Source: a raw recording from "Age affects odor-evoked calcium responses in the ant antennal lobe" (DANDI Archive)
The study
The authors image odour-evoked calcium in the antennal lobe of living clonal raider ants (Ooceraea biroi), using five general odorants, two alarm pheromones or paraffin oil solvent, in ants about two weeks or two months old, to ask whether odour coding differs with age.

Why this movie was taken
It is one of many recordings in that comparison: a 20-day-old worker of the young group given 48% isopropanol, a general odorant, triggered from 2.4 to 7.4 s. The same ant has another 48% isopropanol recording. GCaMP6s, brighter when calcium rises, is in Orco-positive olfactory sensory neurons, whose axons end in the glomeruli. Two-photon, right antennal lobe; up is lateral, right is anterior, though the picture may be rotated or mirrored. Top row: mean of 4 planes 25-70 µm deep; bottom: 4 planes 85-130 µm deep; other glomeruli are missed. Left: fluorescence. Right: dF/F against the first 3 volumes (dark grey no change, brighter a rise, black a fall). 40 volumes, 1.21 s apart, 0-47.18 s; 0.385 µm per pixel. Planes are aligned in x and y only, so depth movement can give flicker or lobe-wide bright and dark mottling; slow dimming can be bleaching.

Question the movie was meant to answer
Does fluorescence in the antennal lobe change around the isopropanol stimulus, and if so where, when and for how long, as distinct from brain movement or bleaching?

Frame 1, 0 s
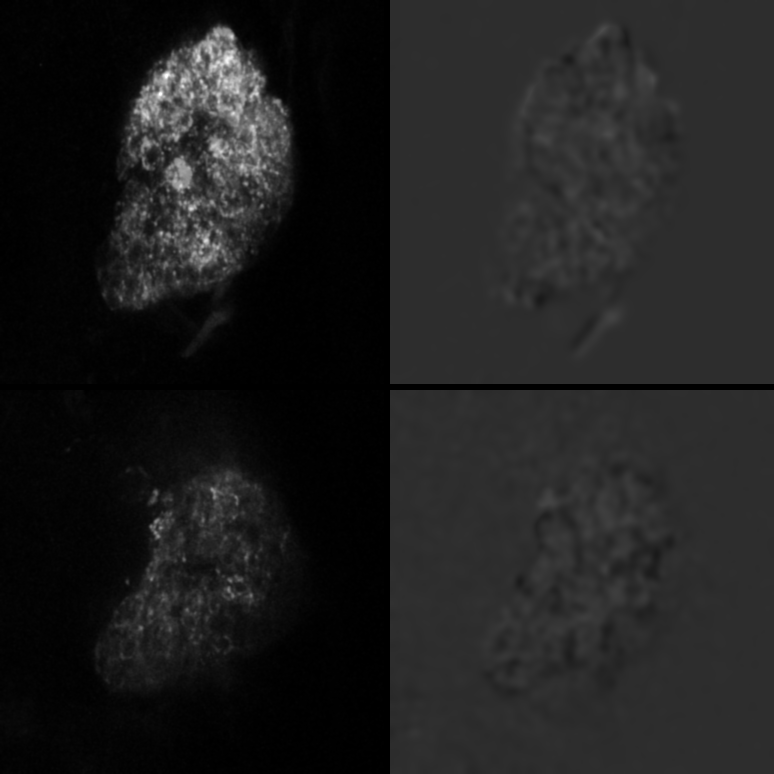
The sensory axon terminals of this young worker's antennal lobe are at rest, with the isopropanol still 2.4 s away. Olfactory sensory neurons in the antenna send axons into the lobe, and in insects generally those expressing the same receptor converge on one glomerulus, where they synapse onto projection neurons and local interneurons. Clonal raider ants have roughly 500 glomeruli, so an odour can be represented by which few of them become active. When odorant opens receptor channels built with Orco, spikes reach the terminals and calcium enters through voltage-gated channels. GCaMP6s reports that presynaptic input, not the output of projection neurons, and its slow decay will outlast the calcium itself.

The resting terminals fill the shallow lobe with grainy neuropil, including one compact, bright glomerulus near a dim central zone that probably holds fewer labelled terminals. The deeper neuropil looks dimmer, at least partly because light is lost with depth. Brightness here reflects indicator amount and axon density as well as calcium, so that glomerulus need not be active. Neither depth shows a distinct glomerulus-sized rise; the weak mottling and edge contrast suit noise and slight movement, and this volume is itself part of the baseline. The experiment now asks which terminals isopropanol recruits, and for how long.

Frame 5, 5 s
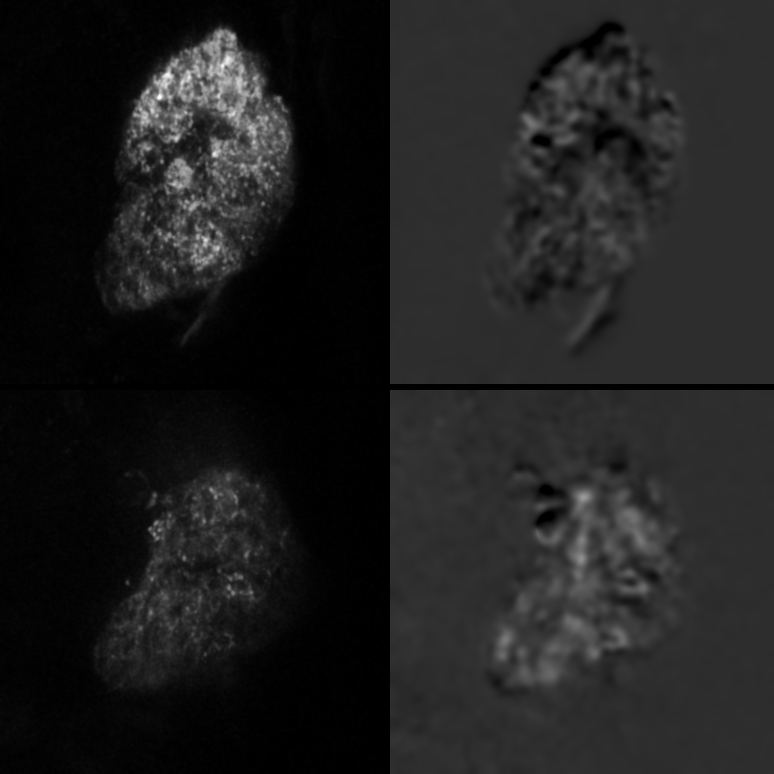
The deep axon terminals are beginning to load calcium about 2.4 s into the odour, most likely because isopropanol is driving many sensory neurons, although the brain has also moved. Mean deep fluorescence is up about 10% at 4.8 s, as patchy brightening through most of the neuropil that does not isolate one glomerulus. The same ant's other isopropanol recording, its 3-hexanone recording and another ant given isopropanol all show a broad deep rise starting in this same volume, which random movement would not reproduce. Odour travel and slow GCaMP6s probably account for the delay.

Movement came first here: by 3.6 s the lobe's shallow edge had darkened, the dim central zone had lost about a third of its signal, and the deep edge carried paired dark and bright bands, marking displaced tissue. If the brain sank slightly, perhaps as the ant moved its antennae or mouthparts, deep planes could gain some brightness from shallower neuropil, so part of this first small rise may not be calcium. The compact shallow glomerulus shows no rise.

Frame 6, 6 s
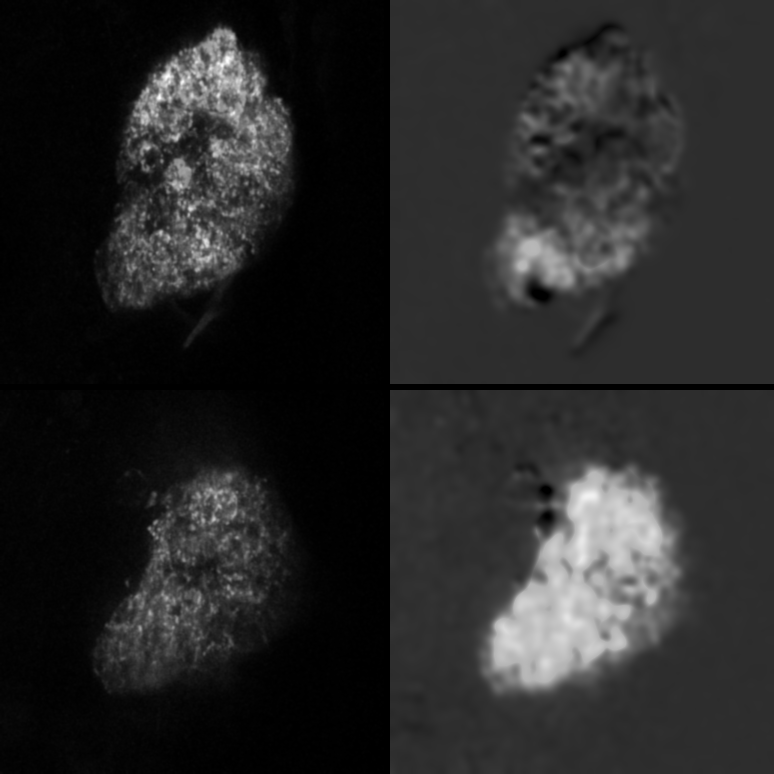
Sensory terminals throughout the deep lobe are now filling with calcium, 3.6 s after odour onset, and the strength of the signal makes a broad response to isopropanol more likely than a shift in depth. Deep fluorescence has gone from about 1.1 to 1.9 times rest in one 1.2 s volume. The gain is uneven, well over two-fold in some patches and under 1.5-fold along the far flank, so terminals are recruited to different degrees, though no single glomerulus stands out. In the shallow lobe the end away from the pointed tip has about doubled while the rest has gained roughly 0-30% and the compact glomerulus stays flat. Both depths gain together, whereas a simple change of focal depth would be expected to trade one against the other.

The brain has still moved a little: the deep edge marks persist, the bright cluster there is about a fifth dimmer, and the deep texture differs from rest, partly because terminals brighten unequally. Alarm pheromones are reported to activate only a few glomeruli in this species, so so broad a response is surprising; the high odour concentration may recruit many receptors at once, but that is a guess.

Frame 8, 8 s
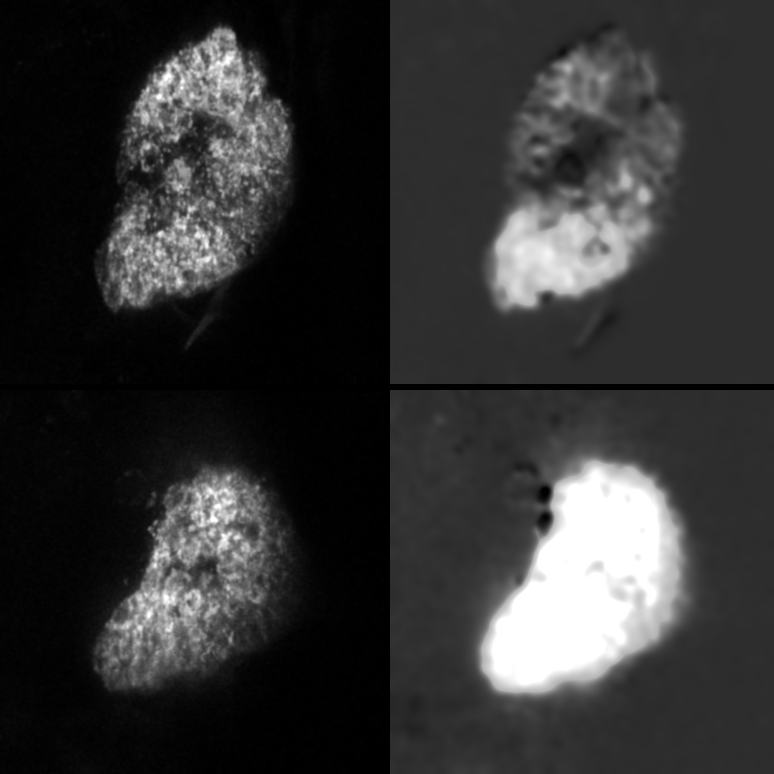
Calcium in the sensory terminals is still climbing about a second after the odour ends, so many neurons are probably still firing or their terminals still depolarised. Deep fluorescence climbs in each volume and is now about four times rest. It exceeds the resting brightness of the shallow lobe, so planes slipping into shallower resting tissue could not supply it, and the deep outline and edge marks barely change. In the shallow lobe, the rise fills in across the end away from the pointed tip, which reaches about four times rest at its far corner.

Lingering isopropanol and slow GCaMP6s kinetics could carry a response past 7.4 s. In fly sensory neurons intense odour pulses also leave firing that outlasts the pulse, although presynaptic inhibition shortens it at the terminals [PMC4994068].

The compact shallow glomerulus remains flat. Small depth changes may still alter the texture: the deep lobe now shows a clearer dark centre and ring-like patches, although unequal calcium loading could reveal the same pattern. The near-saturated deep dF/F hides differences between glomeruli, so this shows a strong regional rise, not an odour map.

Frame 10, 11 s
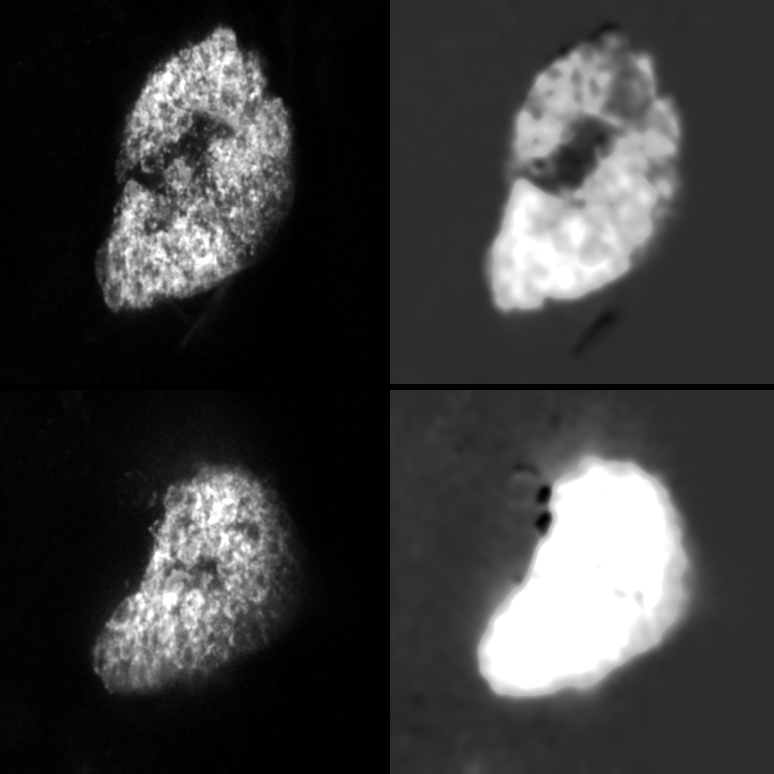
The rise now takes in most of the shallow lobe, up to 3.6 s after the odour ended, so a response that began with isopropanol has become a slow, lobe-wide process. The newest recruits join abruptly: a sharp-edged wedge beside the dim central zone, still near rest at 7.3 s, jumps to more than three times rest by 9.7 s, perhaps one cluster of glomeruli whose terminals load with calcium together. Over the same 2.4 s both flanks brighten toward the tip, where a weaker gradual rise was already under way, while the area around the central zone stays dark. The deep lobe is now between five and six times rest.

Slow GCaMP6s decay can prolong a signal but not keep it climbing, so calcium must still be entering. Lingering odour could sustain firing. A spreading depolarisation driven by extracellular potassium is another possibility: in locust ganglia it travels at about 40 µm/s [PMC2137934], and here the base and flank, some 50 µm apart, rise one to two volumes apart, but this remains a guess. Small movements continue, as the flickering thin process outside the lobe shows, but they cannot explain a several-fold gain at both depths.

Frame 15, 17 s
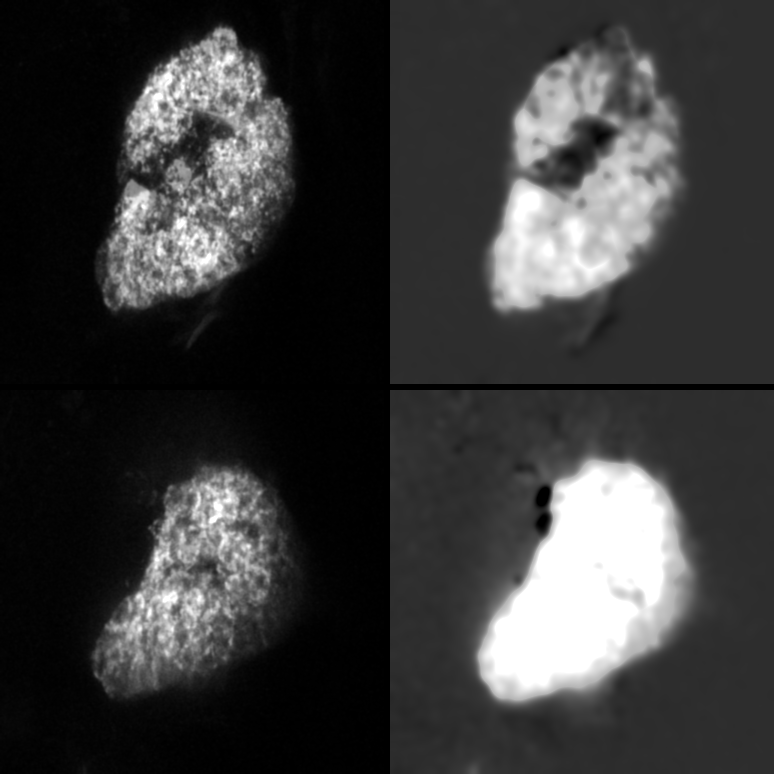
Most axon terminals have stopped gaining calcium and are starting to lose it, nearly 10 s after the odour ended, while one group still climbs. The rise peaks between about 11 and 13 s; the shallow end away from the pointed tip then dims, and by 17 s the deep lobe has given up nearly a fifth of its gain, although deep dF/F stays near saturation except in a small, widening grey patch near its flank. The wedge beside the dim central zone goes the other way, edging up to almost six times rest, so its late-joining terminals are out of step with their neighbours.

GCaMP6s alone would normally fade within a few seconds, so a brief isopropanol response does not account for this plateau. Terminals must still be receiving calcium or clearing it slowly, for example through prolonged depolarisation and slow pumping; that remains a guess.

Both lobe outlines and the deep edge marks hold steady, so no return movement is evident. The thin process outside the lobe flickers between volumes, showing small residual motion. The area around the dim central zone stays dark, still without a glomerulus-sized odour response.

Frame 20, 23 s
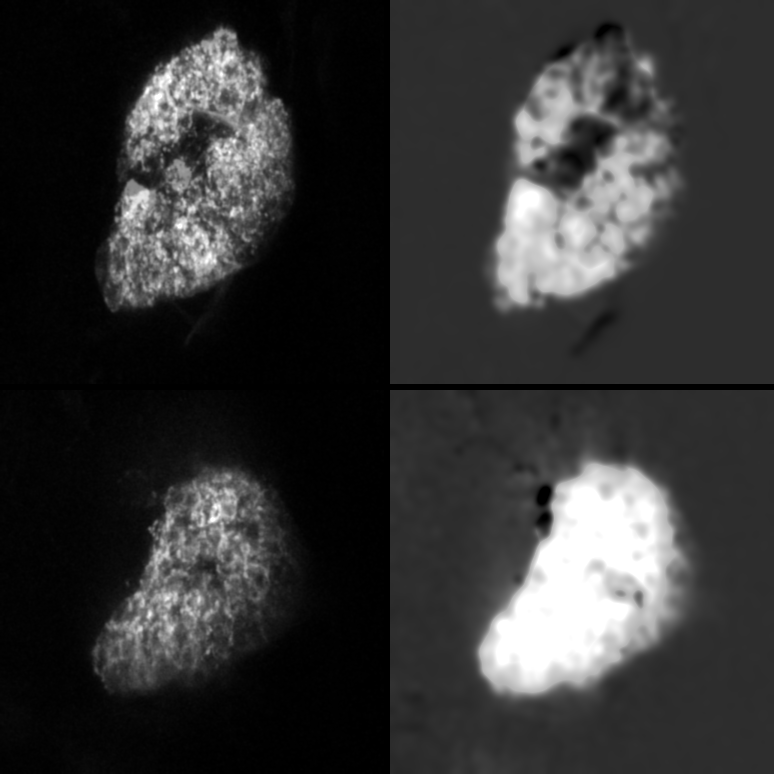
The sensory terminals are losing calcium faster, so the plateau is giving way to an uneven recovery about 10-16 s after the odour ended. Deep fluorescence falls from about 4.8 to 3.4 times rest, and its dF/F, nearly uniform at 17 s, becomes dotted with small grey spots, mostly near the flanks, while the patch there deepens. In the shallow lobe, the signal breaks into rounded patches with darker gaps. The wedge beside the dim central zone is only now at its peak, about six times rest, so the last terminals to join are also the last to begin recovering.

That difference in timing is hard to explain by bleaching and suggests that groups of terminals load and clear calcium at different rates. The finer patchiness is weaker evidence: the deep fluorescence shows a mesh of bright rims around darker interiors, perhaps terminals concentrated in the outer shells of glomeruli, and the patches could follow them, but slight depth drift could also create patches, since the tip and the outside process flicker between volumes. The deep edge marks stay fixed, so the brain has not visibly returned to its original position.

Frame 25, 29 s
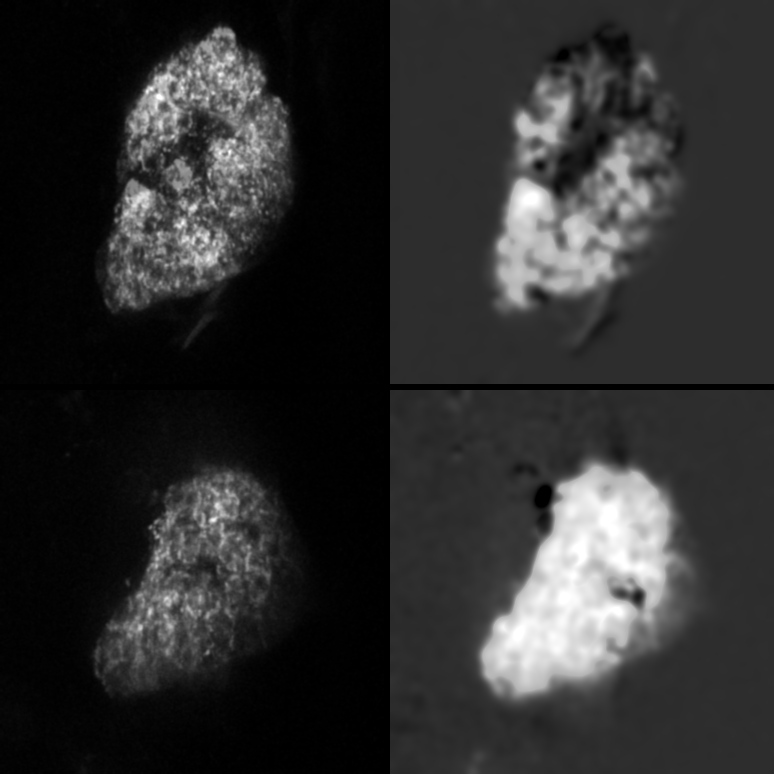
The axon terminals are still recovering gradually at both depths, about 16-22 s after the odour ended. Deep fluorescence falls volume by volume to about 2.6 times rest, so its dF/F drops below near saturation, yet stays well above baseline almost throughout, while the small flank patch develops a core below baseline. In the shallow lobe, signal thins along the flanks and much of the tip lies below baseline, whereas the wedge beside the dim central zone remains the brightest part and has barely begun to fall.

Terminals are probably restoring ion gradients and pumping calcium out slowly, with the wedge lagging. Bleaching adds little: in another ant that showed no lobe-wide response, deep fluorescence fell only about 5% over a whole recording, and the tip here is already down by about 15%. Reduced resting activity after strong stimulation, or a small displacement, would fit that better.

Some shallow rounded patches disappear and return between volumes as the outside process flickers, so small depth shifts shape them. The steady deep decline is not explained by that jitter. The persisting deep edge marks still suggest a slightly displaced brain, and no isopropanol-specific glomerulus has emerged.

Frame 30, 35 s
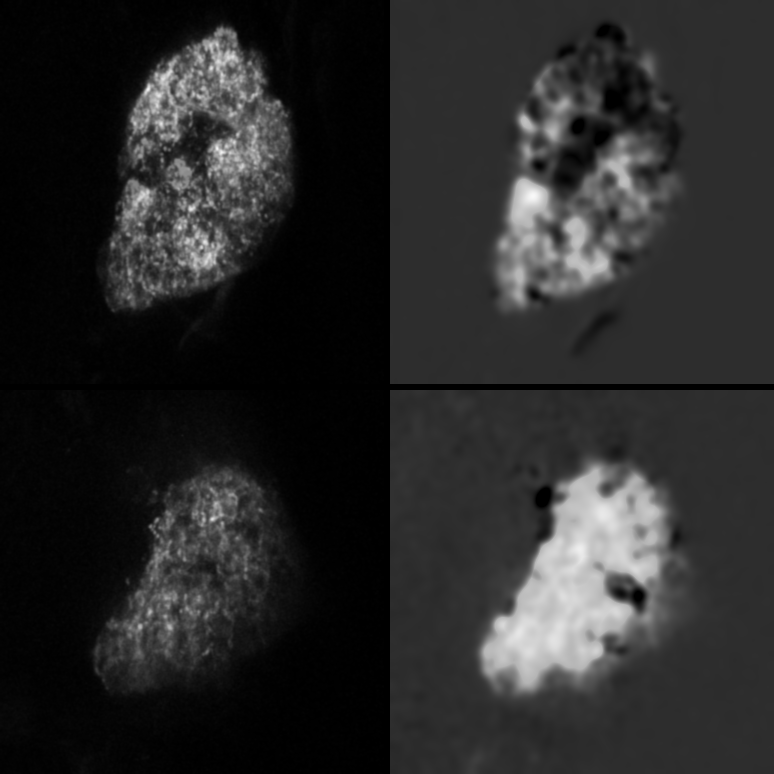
The sensory terminals keep losing calcium slowly, now 22-28 s after the odour ended, and recovery remains incomplete. Deep fluorescence falls fairly evenly to about twice rest, while the flank patch widens and small gaps open along the flank toward one end. In the shallow lobe the below-baseline areas enlarge in the half with the pointed tip. That half had the weaker rise, about 1.6 times rest at its peak against more than three times at the other end, so it has less calcium to clear and returns first. The wedge breaks this pattern: it joined late yet stays brightest, still more than four times rest, perhaps because its terminals clear calcium more slowly.

Gradual calcium extrusion explains most of the decline. Bleaching, only a few per cent in an ant without a lobe-wide response, adds little. A tilted brain easing back could contribute to the gradient, and one of the two dark marks at the deep edge has faded, but the main one persists, so no clear return is visible. The compact glomerulus sits in a below-baseline area, giving no sign of a delayed odour response.

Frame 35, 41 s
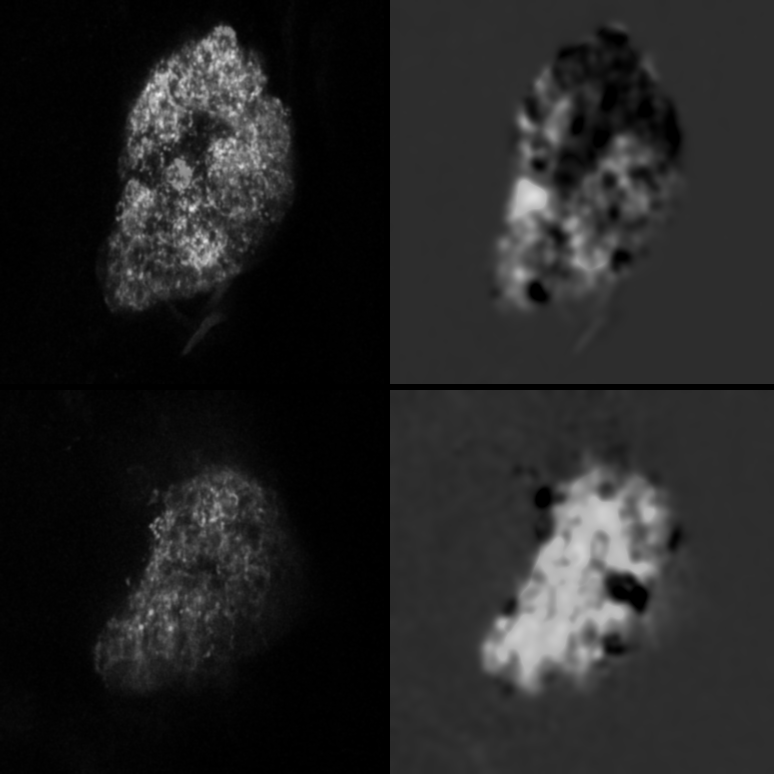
The terminals are still moving slowly toward baseline 28-34 s after the odour, and the deep lobe, at about 1.5 times rest, has lost its uniformity. Grey gaps now open through its interior as well as along its flanks, leaving a bright mesh in dF/F, so some groups of terminals are probably closer to recovery than their neighbours. The shallow end away from the pointed tip also dims, and the wedge beside the dim central zone shrinks to a compact, sharp-edged block still more than three times rest, as if one cluster of glomeruli were holding calcium longest.

Calcium clearance alone should stop near rest, yet much of the tip half lies below baseline and the core of the enlarging deep flank patch has lost about half its resting signal, far more than bleaching would remove. At rest that patch held a bright ring, probably the shell of one glomerulus, which is no longer visible; it has either left the planes or fallen below its resting calcium, perhaps from reduced firing after strong activity. One deep edge mark has nearly gone while the other persists, and the outside process still flickers, so the brain has only partly returned. The compact glomerulus still shows no response.

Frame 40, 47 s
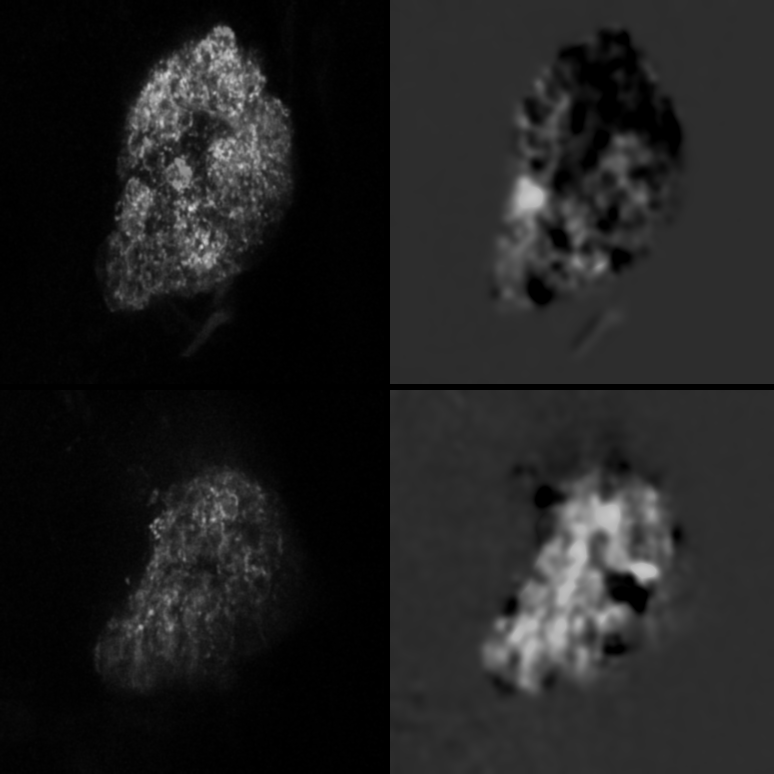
The sensory terminals end the recording 34-40 s after odour offset, still without a clean return to rest. The deep decline is slowing as it nears baseline, to about 1.3 times rest, and leaves separate bright groups where the interior was nearly continuous, so calcium is probably nearing rest in some terminals before others. In the shallow lobe, the end away from the pointed tip approaches baseline while the tip half sinks further below it, which calcium clearance alone would not produce; reduced resting activity or displaced tissue must probably contribute, with little from bleaching.

The block beside the dim central zone is fading too, but remains about 2.7 times rest. The same wedge joins late and lingers in this ant's other isopropanol recording and its 3-hexanone recording, so slow calcium clearance in one glomerular cluster fits better than tissue newly moved into the planes. A small deep spot brightens by 46 s against the dark flank patch; that pairing suggests local displacement more than a late response.

Overall, a broad rise began during isopropanol, outgrew it and decayed over tens of seconds, without a distinct, odour-locked glomerulus. The same ant's other isopropanol recording repeats it, with the same onset and a later peak.

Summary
Orco-positive sensory neurons carry odour signals from the antenna to glomeruli, where GCaMP6s reports calcium in their axon terminals. At rest (0 s), labelled neuropil surrounds a dim central zone and one compact glomerulus. Isopropanol was triggered at 2.4 s; edge changes at 3.6 s showed movement, then deep fluorescence rose broadly from 4.8 s. The rise filled the shallow end away from the pointed tip by 8 s and took in both flanks and a sharp-edged wedge by 11 s, bypassing the central zone. The deep lobe peaked at between five and six times rest and the shallow lobe at about twice rest near 11-13 s. Most terminals were fading by 17 s, while the wedge climbed until about 22 s. By 47 s the deep lobe was about 1.3 times rest, the wedge still about 2.7 times, and the tip half below baseline.

The whole series favours a real, slow, lobe-wide calcium rise with minor movement. At its peak the deep lobe outshone the resting shallow lobe while both depths gained together, which displacement cannot produce.

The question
Largely answered. Fluorescence clearly changes: it rises during the odour (4.8 s), keeps growing after offset at 7.4 s, plateaus near 11-13 s and outlasts the stimulus by tens of seconds. It covers nearly all the deep lobe and most of the shallow lobe except the central zone and compact glomerulus. Bleaching cannot cause the rise, and a loss of only about 5% in an older ant given propionic acid, which showed no lobe-wide rise, suggests it explains little of the late undershoot. Movement contributes locally, as the edge marks and flickering process show. The same ant's other isopropanol recording and its 3-hexanone recording show the same deep rise from the same volume, and two other ants given isopropanol show smaller broad rises. The response is therefore tied to stimulation but not specific to isopropanol. No discrete, odour-locked glomerulus appears, near-saturated deep dF/F could hide one, and no solvent trial was compared.

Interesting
First, the rise grows in two steps: deep lobe and shallow base during the odour, then wedge and flanks at about 10 s. The second step repeats in this ant at about 11 s with 3-hexanone and 13-16 s in the other isopropanol trial, so its timing is looser than that of the first. This could be a spreading depolarisation carried by extracellular potassium, which in locust ganglia travels at about 40 µm/s [PMC2137934], rather than odour coding. Confidence is good in the two steps, low in the cause. Faster volumetric imaging with a potassium sensor or field electrode, plus solvent trials, would test it.

Second, the central zone and compact glomerulus never visibly join. The zone may hold few labelled axons; the glomerulus may be less excitable or isolated by glia, but its core is unusually steady and noise-free, so detector saturation may hide a rise. Confidence is low; imaging at lower laser power and direct potassium depolarisation would help.

Third, the wedge joins late, reaches six times rest and clears last. Because it does so in all three recordings from this ant, a glomerular cluster with delayed recruitment and slow clearance is likelier than shifted tissue. Confidence is moderate; staining glomerular boundaries afterwards could decide.

